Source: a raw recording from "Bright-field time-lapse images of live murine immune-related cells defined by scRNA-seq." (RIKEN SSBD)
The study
Single live mouse cells were filmed in bright field, then isolated by an automated cell picker and profiled by single-cell RNA sequencing, which gave each cell its type. One set covers three cell lines (T cell, leukemia, hematopoietic progenitor); the other covers primary CD4+ T, CD8+ T and B cells from blood.

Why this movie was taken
It is one of many single-cell recordings in a collection pairing label-free images with a sequencing-defined type; it was not chosen for a particular event. This cell was assigned to the T cell line; the lines were imaged as a mixture (inferred from the file name). No treatment, stimulus or control is recorded; medium, temperature and substrate are unknown. Nikon Ti2-E inverted microscope, 20x objective, one focal plane, greyscale; brightness is optical contrast and depends on focus, not a reporter. 30 frames, 1 min apart, 0 to 29 min, none dropped or averaged. Field 32 x 32 µm, enlarged 4x (bicubic) from 100 x 100 px to 0.08 µm per pixel, so fine detail is limited; contrast is fixed. The crop appears re-centred on the cell in each frame (inferred), so travel cannot be measured and surrounding objects may shift. Any other cell in view is of unknown type.

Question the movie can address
What do the outline, size and internal texture of this cell look like, and do they change over 29 min?

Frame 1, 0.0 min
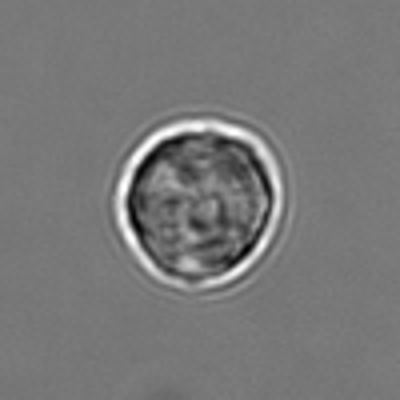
This is a single living mouse T cell, later assigned to the T cell line by its RNA. A cell like this has a large nucleus, a comparatively thin cytoplasm with mitochondria and vesicles, and an actin cortex beneath the plasma membrane. In lymphocytes generally, cortical tension pulls an unattached cell toward a sphere, while adhesion or chemokine signals let actin polymerise at one side and myosin contract at the other, giving a front and a trailing uropod. With no stimulus recorded, the movie asks how far the cell's outline, size and internal texture change on their own over 29 minutes.

At the start the cell is rounded and unpolarised. Its continuous, smooth edge shows no lamellipodium, uropod or bleb, only slight flattening and a shallow point at one end, so the cortex is probably holding it under fairly even tension. It spans roughly 11–13 µm, much larger than a typical resting mouse T cell (about 6–7 µm), as expected of a growing line. The mottled interior probably mixes organelles and nuclear structure, but no nuclear boundary can be traced with confidence. The intact rim and textured contents suggest a viable cell, and rounding alone does not show mitosis: no chromosome plate is evident.

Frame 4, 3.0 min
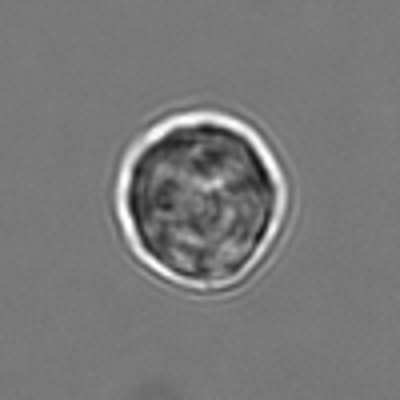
The T cell's surface is active although it stays round: its cortex bulges and flattens locally within a minute, with no lasting front or uropod. At 1 min a broad, low bulge bordered by two shallow notches stands out on one flank. By 2 min it is no longer distinct and the outline is faceted all round, and by 3 min longer flattened stretches meet at a blunt corner on that same flank. Overall size barely changes, so the cell is redistributing its surface, not clearly growing or shrinking. This weakens my earlier idea of fairly even cortical tension. Actin assembly and myosin contraction probably vary from patch to patch, though a low bleb or slow rolling of an uneven cell could give similar outlines.

The mottled interior keeps part of its pattern from one minute to the next, including a rounded, slightly darker area about 3–4 µm across near the centre at 1 and 2 min. That makes a large roll within any one minute less likely, although most single organelles still cannot be followed. Gradual organelle movement, slow rotation and small focus shifts could all contribute to the rest. No chromosome plate or furrow appears.

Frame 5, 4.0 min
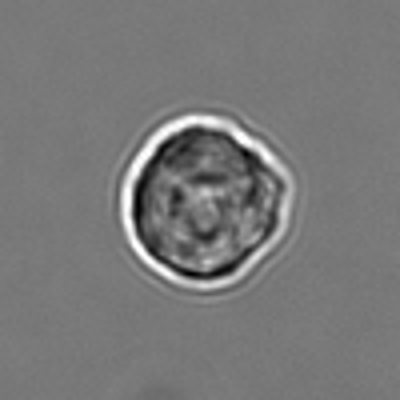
The T cell is pushing out one side of its surface. The flank that held a blunt corner a minute ago now carries a broad, low shoulder, set off from the rounder cell body by a shallow dent on each side. The rest of the outline stays smooth and round, so the deformation is local, and overall size changes little.

The shoulder has texture inside, and a dark, broken arc separates it from the body, roughly continuing the body's curve. Cytoplasm has probably moved into a weaker patch of cortex, with the arc marking either the old cortex, as at the base of a bleb, or the nuclear edge. Its angular outline would also fit actin-driven protrusion, and bright field cannot separate the two. Its return to the flank that bulged at 1 min hints at a persistently softer or more active region. Much of the internal pattern carries over from 3 min, so the shoulder probably grew in place and was not rolled into view.

A short dark bar inside lies close to a patch that was already dark at 3 min. It is too short and too poorly defined to call a chromosome plate.

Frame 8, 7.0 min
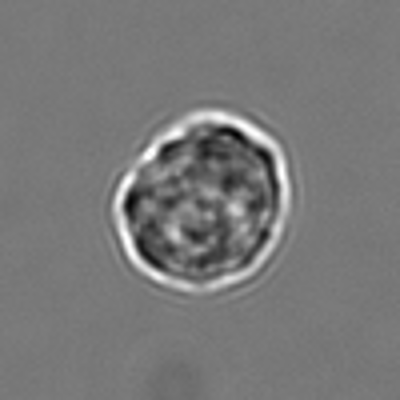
The T cell takes back its shoulder, then deforms on the opposite flank and stretches. The shoulder is lower and broader by 5 min, and by 6 min that side follows a smooth curve again. Blebs in other cells expand for about 10–30 s and are then retracted over 1–2 min as new actin and myosin rebuild the cortex beneath them (PMC4632591), so this pace fits. An actin-driven protrusion can collapse just as fast, so the timing does not separate them. The internal pattern largely holds from 4 to 6 min, so rolling is unlikely to have carried the shoulder out of view.

By 7 min the opposite flank, which showed only a small step at 6 min, has flattened into an uneven, slightly dented stretch ending in a blunt corner. The cell lengthens along that flank, from about 14 to nearly 15 µm, while its width stays near 13 µm. This weakens my idea of one persistently soft region: weak or contractile patches probably form and fade around the cortex. The cell still has no stable front or uropod.

The dark bar is shorter and less regular at 5 and 6 min and is not a defined plate at 7 min, which argues against metaphase.

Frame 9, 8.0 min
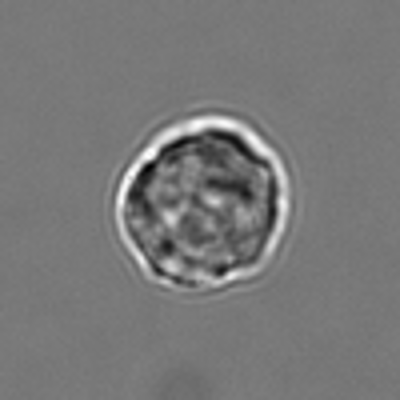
The T cell rounds out the flank that was dented a minute ago and deforms elsewhere. That flank now follows a smooth, convex curve, while more than a quarter-turn away the cell carries a low, broad bulge between two shallow notches, and another slight dent lies across the cell from it. The bulge's bright rim is faint and broken, so the cell edge is probably thin or sloping there, as in a young bleb or a flat actin-driven protrusion. The cell shortens to about 14 by 13.5 µm, so it is again redistributing surface and cytoplasm. Probably the cortex recovers tension in one patch as it slackens in another, with myosin pinching at the notches. The appearance of several sites within a minute favours shifting cortical activity over simple rolling of one fixed shape, but does not exclude rotation.

Inside, a dark bar about 3–4 µm long lies off centre. It resembles the one at 4 min, but is short for an edge-on metaphase plate and was not a defined bar at 7 min. A nuclear fold or clustered organelles fits as well, so mitosis remains unsupported.

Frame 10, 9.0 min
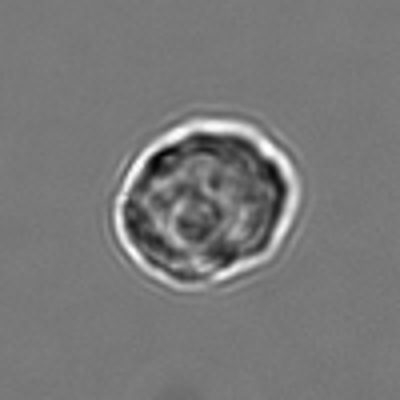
The T cell stretches along one axis as its cortex rearranges again. Its long dimension reaches nearly 15 µm while the cross dimension is about 13 µm. The side beside the slight dent seen at 8 min now bulges outward, and the low bulge has narrowed to a blunt corner bordered by straighter stretches. Uneven cortical contraction is probably shifting cytoplasm toward slacker patches. Elongation alone does not show polarity, there is still no distinct front or uropod, and a change in tilt could produce the same outline.

Inside, the dark bar has gone, further weakening any reading of it as a metaphase plate. A rounded, darker body about 4 µm across, edged by a brighter rim, stands out near the centre, where only a vague dark patch lay before. It could be a large nucleolus, a nuclear lobe or a vacuole. Rotation or a small focus shift may have revealed it, so it need not be newly formed.

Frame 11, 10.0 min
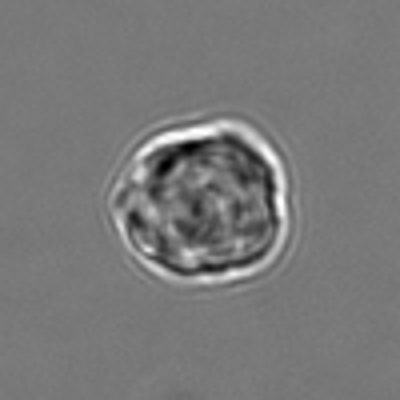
The T cell pushes out a blunt, pointed protrusion on one flank while the opposite flank flattens and dents slightly. The protrusion's edge is much fainter than the thick bright rim elsewhere, so this part of the cell is probably thinner, though a tilt out of focus would also weaken the rim. It has texture inside, and broken dark patches lie between it and the cell body, much like the shoulder at 4 min. A thin, angular, textured edge fits an actin-driven protrusion somewhat better than a smooth, rounded bleb, but bright field cannot settle it. The corner present at 9 min has rounded off, so earlier deformations still fade as new ones form.

A protrusion opposite a flattened flank could be the start of polarity, but one frame is too little to call it. The outline is slightly smaller, about 14 by 13 µm, which tilt or thickening could explain without volume loss. The rounded central body has lost its rim, so it was probably a passing view of internal structure rather than a stable vacuole.

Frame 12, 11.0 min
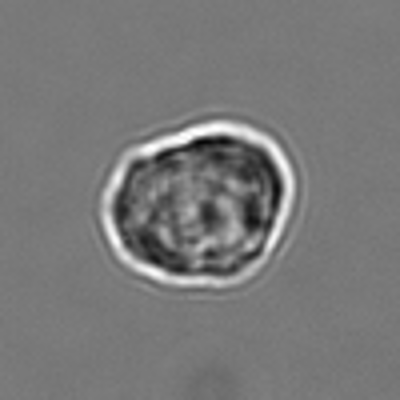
The T cell broadens its pointed protrusion into a full, rounded end instead of simply pulling it back. That flank now has the same thick, bright rim as the rest of the cell, and the broken dark patches that set it off from the body are gone. Cytoplasm has probably filled the thin region while a continuous cortex formed beneath the membrane. A bleb can mature this way, but so can an actin-driven protrusion that widens, and a change in tilt or focus would also restore the rim.

The opposite flank has lost its dent and bulges outward, so both ends are blunt, which weakens my suggestion of a front forming at one end. The cell is now a blunt oval, about 15.5 by 13 µm, longer than at 9 min and along nearly the same axis. The stretch has therefore held its direction for about two minutes, and one long side, already straight at 10 min, is now slightly dented. Cortical tension along the sides may be pushing contents toward both ends, though neither end looks like a front or uropod. Internal dark patches have rearranged again, without a chromosome plate or division furrow.

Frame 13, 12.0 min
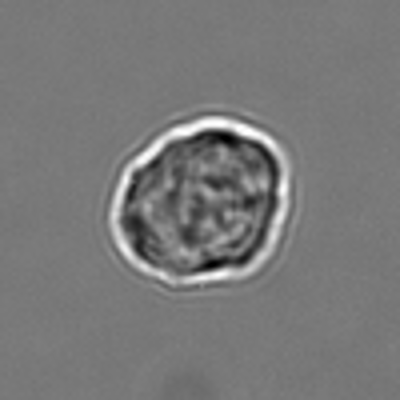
The T cell stays stretched while its outline becomes more faceted. Its long dimension is still about 15 µm and its cross dimension about 13 µm, with the long axis turned only slightly from 11 min, so the oval is not collapsing quickly. It has now kept roughly one direction since 9 min. Tension may be higher along the sides than at the ends, with cytoplasm held toward both ends. A slow tilt or an uneven resting shape could also keep the outline long. Neither end carries a lamellipodium or uropod, so elongation still does not amount to polarity.

The flattening along one long side persists from 11 min and is now broken into straighter facets with a low bulge beside it. On the opposite side, a blunt corner has formed next to a flat stretch. A deformation that lasts more than a minute suggests that some cortical patches stay contracted longer than others, with actin and myosin remodelling around them. The facing flat sides do not deepen into a furrow.

Inside, the two compact dark bodies seen at 11 min have given way to smaller scattered patches, so they were probably passing views of organelles or nuclear structure. The rim remains intact all round, consistent with a viable cell.

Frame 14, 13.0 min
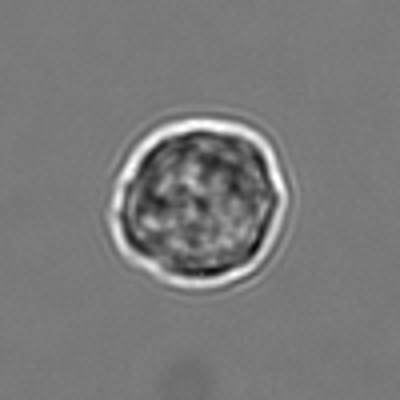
The T cell gives up much of its stretch, smooths the side that had stayed flattened and deforms at other sites. It shortens from about 15 by 13 µm to 14.5 by 13.5 µm, so its cortex is probably evening out the tension that had kept it oval, though tilt could also shorten the outline. The flattened side now follows an even, convex curve and its low bulge is gone, so that patch of altered tension lasted about two to three minutes. The flat stretch and blunt corner on the facing side have rounded outward too, with a shallow dent beside them. About a quarter-turn away, a new blunt point rises between two straighter stretches. Its rim stays bright and continuous, unlike the thin-edged protrusion at 10 min, so this is probably cortex bent between two tauter patches, though a small actin-driven push or rolling could look the same.

The cell is still redistributing its surface, without polarity or a furrow. Inside, the texture is now a coarse scatter of patches. A thin arc just beneath one flank could be the nuclear edge or an optical fringe of the rim.

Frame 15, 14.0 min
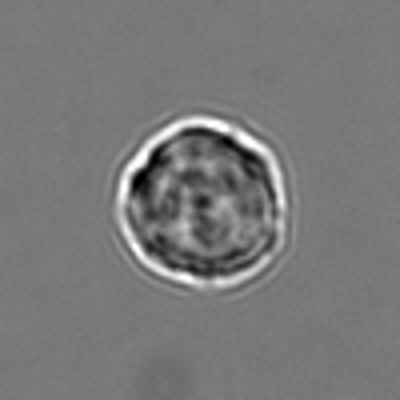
The T cell again relaxes one set of surface deformations and forms another. The blunt point seen at 13 min has merged into a longer, gently curved side, and the dent across the cell from it has filled out. Two flanks that were smoothly convex are now flattened and slightly dented, leaving a broad, blunt dome between them. Myosin probably tightens the cortex in those two patches while cytoplasm shifts toward slacker membrane, though rolling could also bring a different profile into view. The cell measures about 13.5 µm both ways, with no front, uropod or furrow.

Inside, a fine double arc follows the side opposite the dome, roughly 1–2 µm beneath the rim. It is longer and clearer than the arc at 13 min and lies along a different side. It could be the nuclear edge under a thin layer of cytoplasm, but an arc parallel to the rim could also be an optical fringe. A dark spot about 1 µm wide near the centre, close to one at 13 min, might be a nucleolus or an organelle.

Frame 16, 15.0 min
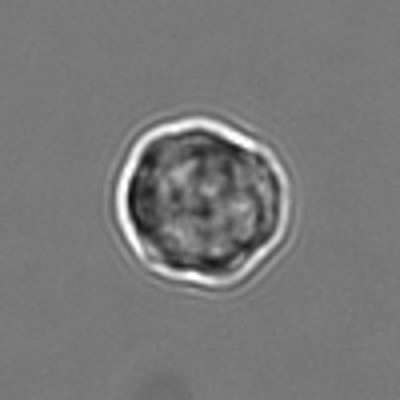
The T cell fills out one of its two flattened flanks but keeps the other taut, so neighbouring cortical patches recover at different rates. The first now curves outward. The second stays straight and ends in a small notch, beyond which the cell surface bows out in a low bulge with a thinner, fainter rim. The side opposite the dome, smooth a minute ago, is now faceted and slightly dented. Myosin has probably tightened new patches there while cytoplasm moved into slacker ones, though rolling remains possible. The cell stays near 13.5 µm across, without a front or furrow.

The double arc has gone from its former side, and a dark curved line now lies about 1.5 µm beneath the bulge. Pale pockets separate the dark inner margin from the rim at two blunt corners. An edge that does not simply follow the rim fits a rounder nucleus within deformable cytoplasm better than an optical fringe, but old cortex beneath the bulge could also explain the line.

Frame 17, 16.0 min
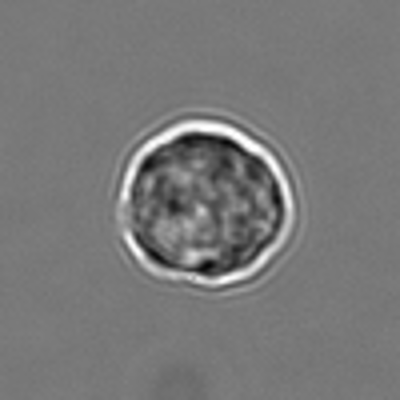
The T cell consolidates the low bulge it had at 15 min and smooths its outline, while staying slightly oval. The bulge's faint rim is now thick and bright, the notch beside it is shallower, and the dark line beneath it has gone. A bleb would do this as new cortex forms under its membrane and the old cortex at its base disassembles, though a change in tilt or focus fits too. The pale pockets at the two blunt corners have also gone, and the dark inner margin again mostly follows the rim, so my case for a visible nuclear edge is weaker.

On the side across from that bulge, the bright rim fades over about 2.5 µm, where the surface bows out very slightly. The cell edge is probably thinner or sloping there, perhaps at the start of a small bleb or actin-driven protrusion; this need not be a membrane break, and the contents show no sign of leaking out. The cell is about 14 by 13 µm, without polarity or a furrow.

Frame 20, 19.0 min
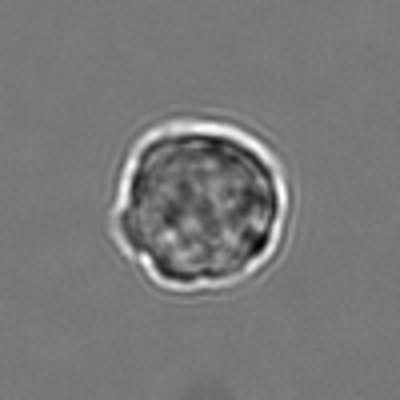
The T cell becomes nearly circular, then deforms again, and the thin-edged patch from 16 min becomes a distinct bulge. At 17 min the outline is close to a circle about 13 µm across, so cortical tension was probably briefly more even. It is not fully even: the rim gap remains on that flank, and another flank keeps a short straight stretch that ends at a corner with a thin rim. By 18 min the cell is faceted and stretched to nearly 15 by 13 µm. A low bulge with a fainter rim lies between two small notches on another flank, but it has merged into a smooth curve by 19 min.

The original patch instead persists. It bows out at 18 min, forming one end of the stretched cell, and by 19 min it is a thin-rimmed bulge about 4 µm wide and 1 µm high, pinched at both edges. This supports local cortical weakness there. Blebs in other cells expand in about 10–30 s (PMC4632591), so repeated small blebs or a slow actin-driven push may fit better. At three minutes, it outlasts earlier local bulges, although rolling remains possible.

The cell shows no stable front, chromosome plate or furrow.

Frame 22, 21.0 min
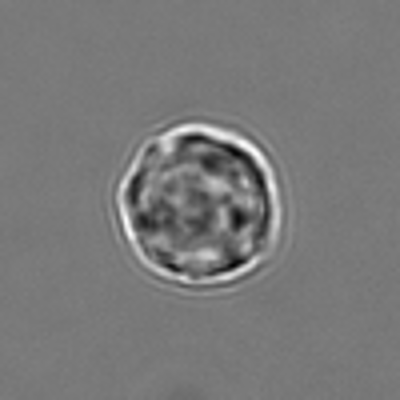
The T cell pulls in its thin-rimmed bulge within a minute and rounds up, much as it did at 17 min, then deforms again. At 20 min the outline is nearly a circle about 13.5 µm across, with a thick, unbroken rim where the bulge had been. New cortex probably closed over the weak patch and drew it in. A compact dark patch just beneath the cortex stays on the same flank, shifting only slightly, so if it is one structure, large in-plane rolling did not carry the bulge out of view.

By 21 min a nearby flank has flattened into a thin-rimmed stretch about 4 µm long, bordered by a notch with a bright patch inside and by a blunt corner. Myosin may be pinching the cortex at the notch beside a thinner membrane patch. The cell is now about 13 µm across and its rim is thinner; tilt or focus could explain both without volume loss.

Curved texture and pale pockets hint at a rounded nucleus, but its edge remains incomplete.

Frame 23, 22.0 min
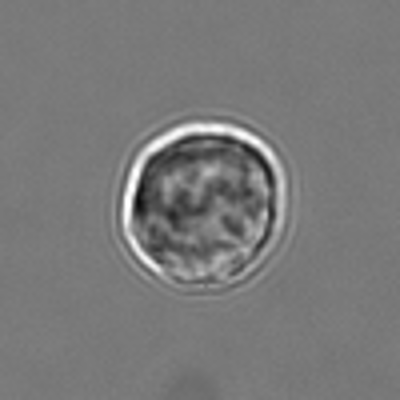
The T cell rounds up again by closing its notched flank, while another patch of its surface thins. The thin-rimmed stretch and notch seen at 21 min are replaced within a minute by a gently curved edge with a thick, continuous rim. Actin and myosin have probably rebuilt the cortex there, as at 20 min. The cell stays about 13 µm across, and most of its rim is thick again, so the overall thinning at 21 min was probably tilt or focus rather than shrinkage.

More than a quarter-turn away, the rim now fades over about 5 µm along a low, slightly flattened arc with pale contents beneath. That edge is probably thinner or sloping, perhaps slack cortex before another bulge, but it does not yet protrude. Tilt could produce it too, and the rim has tended to look fainter on this side all along.

The internal pattern no longer resembles the one at 21 min, and the compact dark body cannot be matched with confidence, so some rolling or a focus shift may have contributed. The curved texture that hinted at a rounded nucleus has gone, weakening that reading.

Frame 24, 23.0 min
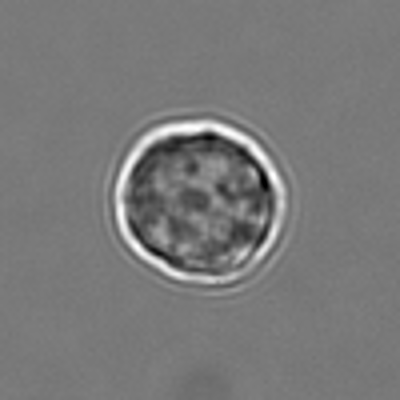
The T cell thickens the edge of its faint patch instead of letting it balloon out. The rim there is bright and continuous again after a minute, though still a little thinner than elsewhere, and no bulge has formed. Actin and myosin probably reinforced slack cortex before it could give way, but a slight tilt would also restore the rim. A shallow dent now borders this patch, and a blunt corner beside a flattened stretch has appeared across the cell, so contraction still seems to shift between sites. The cell remains about 13 µm across, without polarity or a furrow.

Inside, a rounded dark body about 2 µm wide lies near the centre, with smaller spots nearby. Nucleoli or the dense heterochromatin clusters typical of mouse nuclei are possible, as are organelles; a focus shift may have revealed them.

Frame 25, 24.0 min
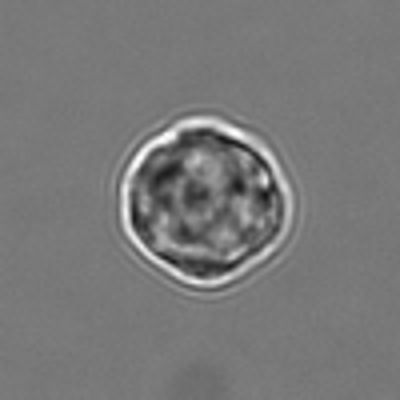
The T cell pushes out the patch that had thinned at 22 min and thickened at 23 min. That flank is now a blunt cap about 7 µm wide with straight shoulders, so the reinforcement I inferred last time only delayed the deformation, or the thicker rim was partly tilt. The cap's rim is continuous, unlike the thin-edged bulges at 10 and 19 min, and a pale arc inside separates its darker contents from the body. Cytoplasm has probably moved into slack cortex, with the arc marking the nuclear edge or old cortex at the base. Across the cell, the blunt corner has broadened into a low bulge beside a new notch, perhaps pinched by myosin. The cell remains near 14 µm across, without a lasting front or furrow.

The dark body near the centre keeps roughly its size and place, and a smaller spot beside it can probably be matched. This persistence favours a nucleolus or heterochromatin cluster over a passing focus effect, and argues against large rolling this minute.

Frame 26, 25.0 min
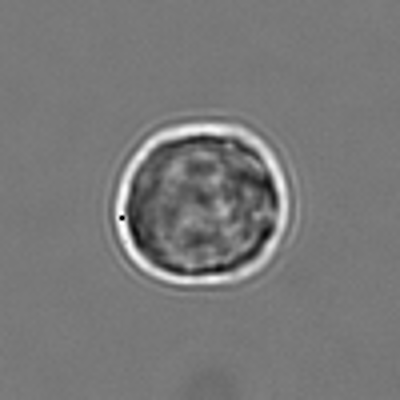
The T cell pulls its blunt cap back in and settles into a smooth, slightly flattened oval. The straight shoulders give way to an even curve, the notch across the cell closes, and the length along the cap's axis falls from nearly 14 to about 13 µm while the width holds near 14 µm. Myosin has probably retightened the cortex over the cap and pushed its cytoplasm back into the body. The retraction takes no more than a minute, as with the bulge that was gone by 20 min, so local tension seems to recover quickly. The outline has lost its corners but is no closer to a circle, and one flank remains slightly straight, without a front or furrow.

The pale arc disappears with the cap, which fits old cortex dismantled at its base somewhat better than a nuclear edge. The thicker rim and softer interior also suggest a focus shift, so this is weak evidence. The central dark body is now only a smaller, fainter spot, which weakens my nucleolus reading. The sharp black dot on the rim is probably a pixel artefact, not a membrane hole.

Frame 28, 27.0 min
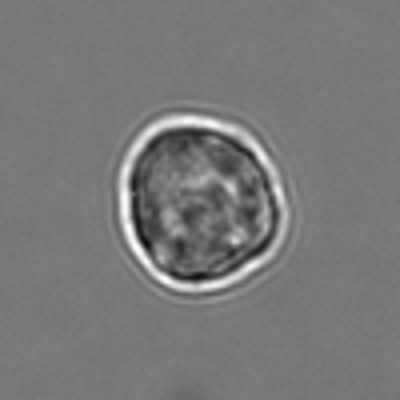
The T cell loses its smooth outline again within a minute, then shifts much of the deformation to one flank. At 26 min the outline is faceted most of the way round, with a blunt point at one end and a small step on one flank. By 27 min the point has rounded off and most facets have softened. The stepped flank instead becomes a low bulge with a thinner rim, and the straight stretch beside it sinks into a shallow dent. Myosin has probably tightened the cortex at the dent while cytoplasm moved into slacker cortex next to it, though tilt or rolling could contribute. The cell measures about 14.5 by 13.5 µm, so it is still reshaping without clear growth, a front or a furrow.

A dark wedge under the step has gone by 27 min, while a fine line now runs just beneath the dent. The line could be a nuclear edge, folded cortex or an optical fringe. Dark spots remain near the centre but change shape, so they do not revive the nucleolus reading.

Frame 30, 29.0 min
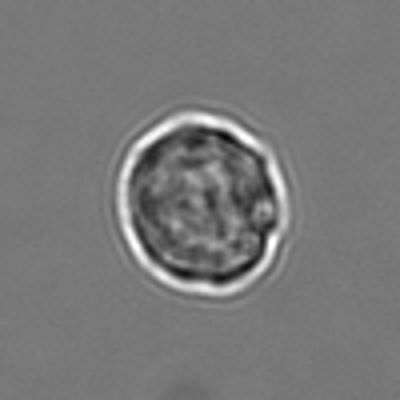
The T cell nearly rounds up at 28 min, then pinches and stretches its surface again by 29 min. The dent seen at 27 min becomes a straighter stretch and then bows outward. The neighbouring flank, which bulged at 27 min, sinks back but keeps a slightly fainter rim, and by 29 min it ends at a sharp notch with a bright, ring-like spot about 1.5 µm wide just inside. Myosin probably pinches the cortex there beside a thinner patch, much as at 21 min. The spot could be a vesicle, trapped cytoplasm or an optical effect of the fold. A dark curved line inside at 28 min is gone a minute later, so it does not establish a nuclear edge.

The cell ends about 14.5–15 µm long and 13.5 µm wide, with an intact rim. Across the movie, its cortex repeatedly deforms and recovers. Local bulges usually fade within one to three minutes, while the stretched oval held from 9 to 12 min, and there is no lasting polarity, clear growth or division. Local contractility is the likeliest explanation, but nothing here reports myosin, and rolling and tilt remain possible contributors.

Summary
This T cell's shape probably depends on an actin–myosin cortex that pulls its surface toward a sphere, while local differences in tension let cytoplasm push some patches out and flatten others. The cell starts nearly round at 0 min, then deforms and recovers throughout. A textured shoulder forms at 4 min and is gone by 6 min. The cell stretches briefly at 7 min, then from 9 to 12 min stays a blunt oval along roughly one axis, sending out a thin-edged point at 10 min and reaching about 15.5 by 13 µm at 11 min. It shortens at 13 min and is close to round at 14 min. It is nearly circular at 17 and 20 min, either side of a thin-rimmed bulge that develops from 16 to 19 min. A cap rises at 24 min and retracts at 25 min, and the cell ends slightly stretched and notched at 29 min.

Most local deformations fade within one to three minutes; the oval lasts longer. No lasting front, uropod, chromosome plate or furrow appears. Blebbing, actin-driven pushing, rolling and tilt cannot be fully separated here.

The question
The movie answers the question partly. It is clear on outline: the cell is rounded but keeps changing, from smooth (0 and 20 min) to stretched (9–12 min), domed (14 min) and notched (29 min). It is fairly clear on size: the outer edge spans about 13–15.5 µm, and the projected area rises and falls with no trend, so I infer no growth. At 0 min the dark inner margin is about 11.5 µm across and the outer rim about 13 µm; the bright rim is partly optical, so the true diameter probably lies between. Volume is unknown from one plane.

Texture is answered least well. The interior is always mottled. Part of its pattern carries over from minute to minute during the first 8 min, but little does at 11–14 or 24–25 min, and almost none survives three minutes or more. Organelle movement, rotation and focus cannot be separated. No nucleus is reliably outlined, although another cell of the same line, filmed the same way, shows a clear rounded internal boundary.

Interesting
1. The cell repeatedly returns to near-round (17, 20 and 28 min, and roughly at 14 and 22 min). Cortical tension may recover after each local failure; blebs elsewhere are retracted over 1–2 min (PMC4632591), a similar pace. I am confident of the pattern, moderately of the cause. Filming LifeAct and a myosin light-chain reporter every second, with and without blebbistatin, would test it; rounding should slow when myosin is inhibited.

2. Thin-rimmed patches sometimes precede bulges (16–19 and 22–24 min), but the second patch thickened first. They could mark weak cortex or weak membrane–cortex attachment. Confidence is low, because tilt also thins the rim. The rim tends to be fainter on the side where the 22 min patch lay, so that one may be partly optical; the 16–19 min patch lay elsewhere. Imaging membrane, actin and ezrin in three dimensions would show whether actin is lost before bulging (bleb) or gathers at the edge (actin-driven).

3. Bright spots sit inside sharp notches at 21 and 29 min. They could be cytoplasm or membrane trapped by a fold, or vesicles, perhaps from fluid uptake. Confidence is low, since folds can focus light. Labelled dextran in the medium plus a membrane dye would distinguish uptake from an optical effect.

